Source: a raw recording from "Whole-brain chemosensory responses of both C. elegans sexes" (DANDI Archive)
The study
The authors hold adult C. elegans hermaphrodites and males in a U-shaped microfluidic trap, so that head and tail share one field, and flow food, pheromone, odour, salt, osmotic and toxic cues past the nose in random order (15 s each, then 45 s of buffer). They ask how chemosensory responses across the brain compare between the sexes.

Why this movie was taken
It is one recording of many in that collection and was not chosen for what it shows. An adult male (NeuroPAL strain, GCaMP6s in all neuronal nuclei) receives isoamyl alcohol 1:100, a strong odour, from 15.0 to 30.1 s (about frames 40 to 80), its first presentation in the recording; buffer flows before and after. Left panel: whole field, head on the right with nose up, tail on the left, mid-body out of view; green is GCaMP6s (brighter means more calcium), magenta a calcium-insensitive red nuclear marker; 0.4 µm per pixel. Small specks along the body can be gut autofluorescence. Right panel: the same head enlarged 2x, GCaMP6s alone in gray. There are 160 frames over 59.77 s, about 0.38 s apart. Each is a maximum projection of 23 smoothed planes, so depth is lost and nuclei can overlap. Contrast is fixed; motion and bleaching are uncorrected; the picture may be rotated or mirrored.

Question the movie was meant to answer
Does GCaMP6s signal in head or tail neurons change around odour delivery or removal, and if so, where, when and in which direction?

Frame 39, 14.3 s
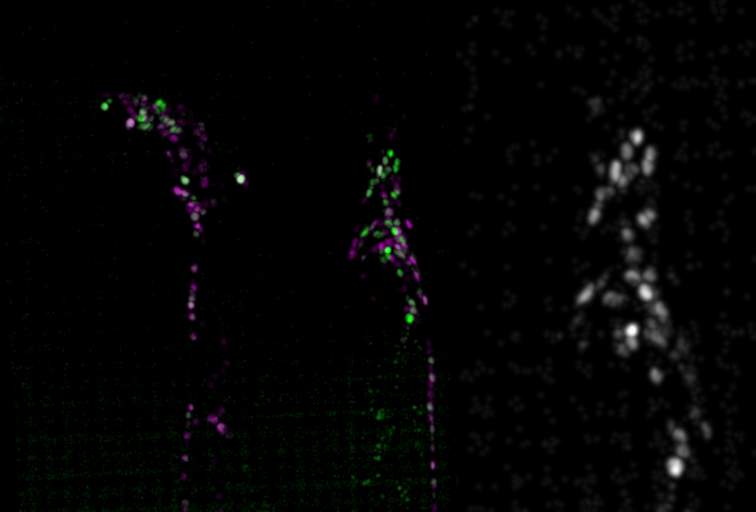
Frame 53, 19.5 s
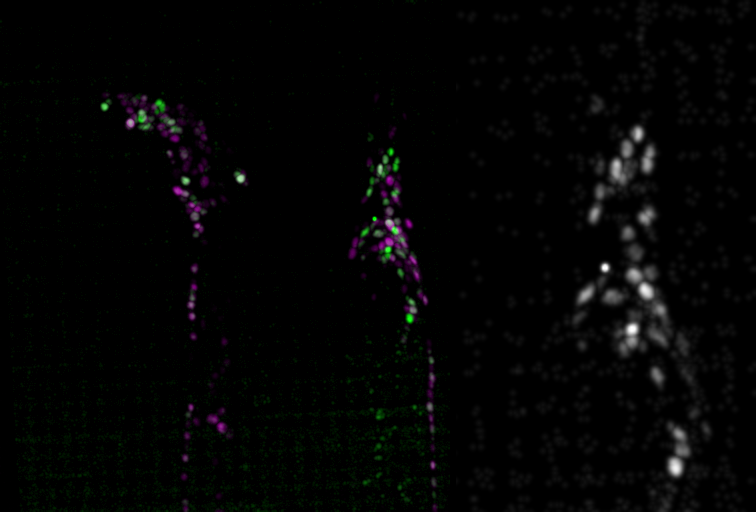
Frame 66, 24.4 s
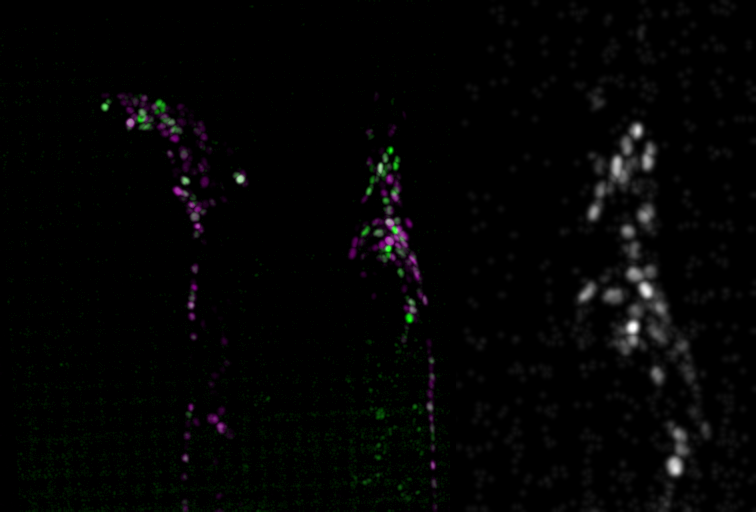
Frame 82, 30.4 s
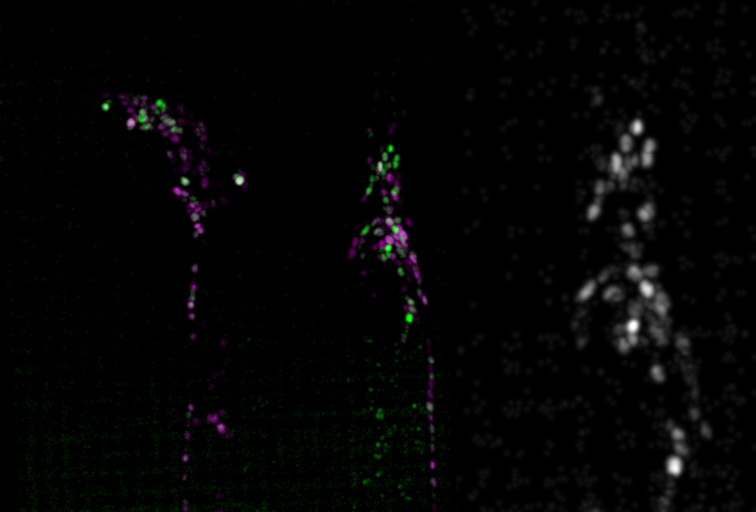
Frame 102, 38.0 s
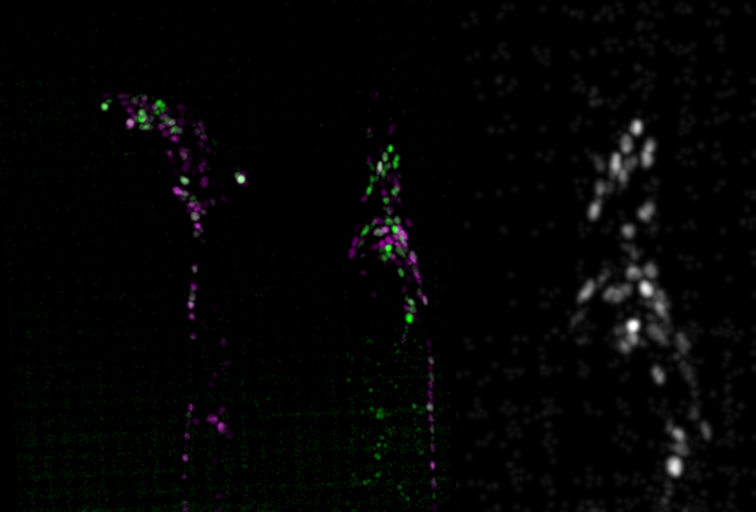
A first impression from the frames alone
Fast ON responders lie in the anterior group, where AWA and ASH cell bodies are not expected. Seen (notes): two nose-ward nuclei rise from 16.2 to 16.5 s in the marker channel, one more than tenfold. They hold through the pulse and are half down by about 33 s, as fast as the front midline responder. Established: amphid cell bodies such as AWA and ASH lie in the lateral ganglia near the nerve ring, whereas the anterior ganglion holds mainly IL, OLQ, URX/URY-type and BAG neurons and, in males, some CEM neurons. Inference: a non-amphid or male-specific neuron may follow the odour, directly, through rapid synaptic input, or as a mechanical response to the flow switch. The earlier AWA/ASH reading fits these two cells poorly.

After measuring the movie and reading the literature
Cells near the nose follow odour and food
In one male worm, two nerve cells in the front group of the head lit up about one second after a strong odour arrived and faded when it left; in two other odour-treated males and one given food extract, one or two unnamed cells in a roughly similar place also rose.

What cannot be tested comes first. The movie has no depth, no NeuroPAL colours and no buffer-to-buffer control, and no hermaphrodite given isoamyl alcohol was available. Cell identity, sex specificity and directness are therefore open.

Two nuclei in the forward head group of this male respond to isoamyl alcohol. Nearly dark before, both cross threshold 1.2 s after the switch, reach half height at 2.3 and 3.0 s, hold through the pulse and lose half 3.0 and 3.7 s after it ends. Neighbouring nuclei are flat. A strict step test returns exactly these two at odour onset and none at removal; 3 of 32 other test times give some hit. The observation is real.

It appears in the channel captioned calcium-insensitive. In six of six movies that channel is the more dynamic one, so the labels are probably exchanged; a reader of the gray panel alone would miss the response.

Repetition is good but not complete. All three isoamyl alcohol males have an anterior step of at least threefold, yet only two have a fast pair; in the third the cells ramp slowly and lie only 7-12 µm ahead of the fast posterior cell. An OP50-supernatant male has two anterior responders, one dim. A copper hermaphrodite has one that adapts, and a NaCl hermaphrodite has none. Over six worms, 5 of 6 onsets show a step, against 14 of 192 other windows; spontaneous rises therefore exist. No removal passes the 2-fold test (0 of 6), though a looser test found small removal rises in two worms. Sustained firing and silence in the one NaCl worm argue against a flow-switch response without excluding it.

Projection could mislead on identity, not on the rise. It keeps position along the body but loses depth, and the gap between head groups is shallow, so overlapping or forward-lying amphid bodies cannot be excluded. Smoothing and clipping inflate the fold change. Excerpting one presentation per worm hides trial-to-trial reliability.

Established anatomy places amphid bodies behind the nerve ring, which favours an anterior-group cell. But the published cue profile of the amphid ADF (1/100 isoamyl alcohol, E. coli supernatant, copper) is the nearest known result (PMC8045692) and fits well; ASH and AWA fit in part. Near-zero marker signal, which I first took as a shared signature, is common among anterior nuclei and tells nothing. What is left as new is only the projected position of the responder. The source paper could not be opened and probably names these cells.

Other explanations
1. Amphid neurons lying far forward in projection (ADF, AWA, ASH, AWB), about 35%. For: ADF is published to respond to 1/100 isoamyl alcohol, E. coli supernatant and, indirectly, copper, and AWA to supernatant; 1% isoamyl alcohol gives inward current in AWA and ASH, with ASH rise time 2 s; AWB calcium rises and holds in Yang et al.. This matches the cue list seen here. Against: projected positions 8-19 µm ahead, on established anatomy.
2. Mechanical or flow-switch response, about 7%. Against: sustained, no step at removal in the 2-fold test (0 of 6), none in the single NaCl worm. Not excluded, since there is no buffer-to-buffer test and that worm is a hermaphrodite.
3. Spontaneous activity that happened to coincide, about 3% for the main pair. Spontaneous anterior rises do occur, including four nuclei before the cue in rec_16066982 and others at sham times.
4. Male-specific CEM neurons: included in the leading reading, below 10% overall. No test for or against; the copper hermaphrodite cell speaks against only if it is the same class.
5. Motion, focus or bleed-through: below 2%.
Direct sensing against fast synaptic or gap-junction drive cuts across 1 and the leading reading; 0.38 s volumes cannot separate them.

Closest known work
Nearest opened: PMC8045692 (review): high isoamyl alcohol assigned to ASH (ADL, AWB); ADF responds to 1/100 isoamyl alcohol, E. coli supernatant and copper; AWA to supernatant. Same: ON responses to these cues. Differs, and left as possibly new: a responder whose body projects into the anterior group; the passages returned name none. If the cells are ADF, nothing is new.
PMC8600271 (opened; patch clamp): 1% isoamyl alcohol gives inward current in ASH and AWA, outward in AWB; ASH latency 0.49 s, rise 2 s. Similar timing, amphid cells.
PMC8830790 (opened): AWB calcium rises and holds in isoamyl alcohol, ASH silent. Sustained ON, different cell class.
PMC13661047 (opened): ON and OFF clusters to bacterial stimuli in head neurons. Passages read name inter- and motor neurons; isoamyl alcohol does not appear in them.
PMC10494711: attempted, not in the open collection.

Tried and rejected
An unregistered difference map was dominated by drift. A fixed-shift ROI list was replaced by registered traces. Rejected as odour responses: (219,402), (224,74) and (189,74), which were already rising or unstable before the cue. Other anterior onset rises not claimed because slow, small or noisy: (191,405), (152,376), (212,377) in rec_16066963 and (198,79), (181,89), (191,78) in rec_16066950. The idea that marker dimness identifies one cell class was tested and dropped. Searches for BAG, CEM and whole-brain isoamyl alcohol responses gave no direct match.

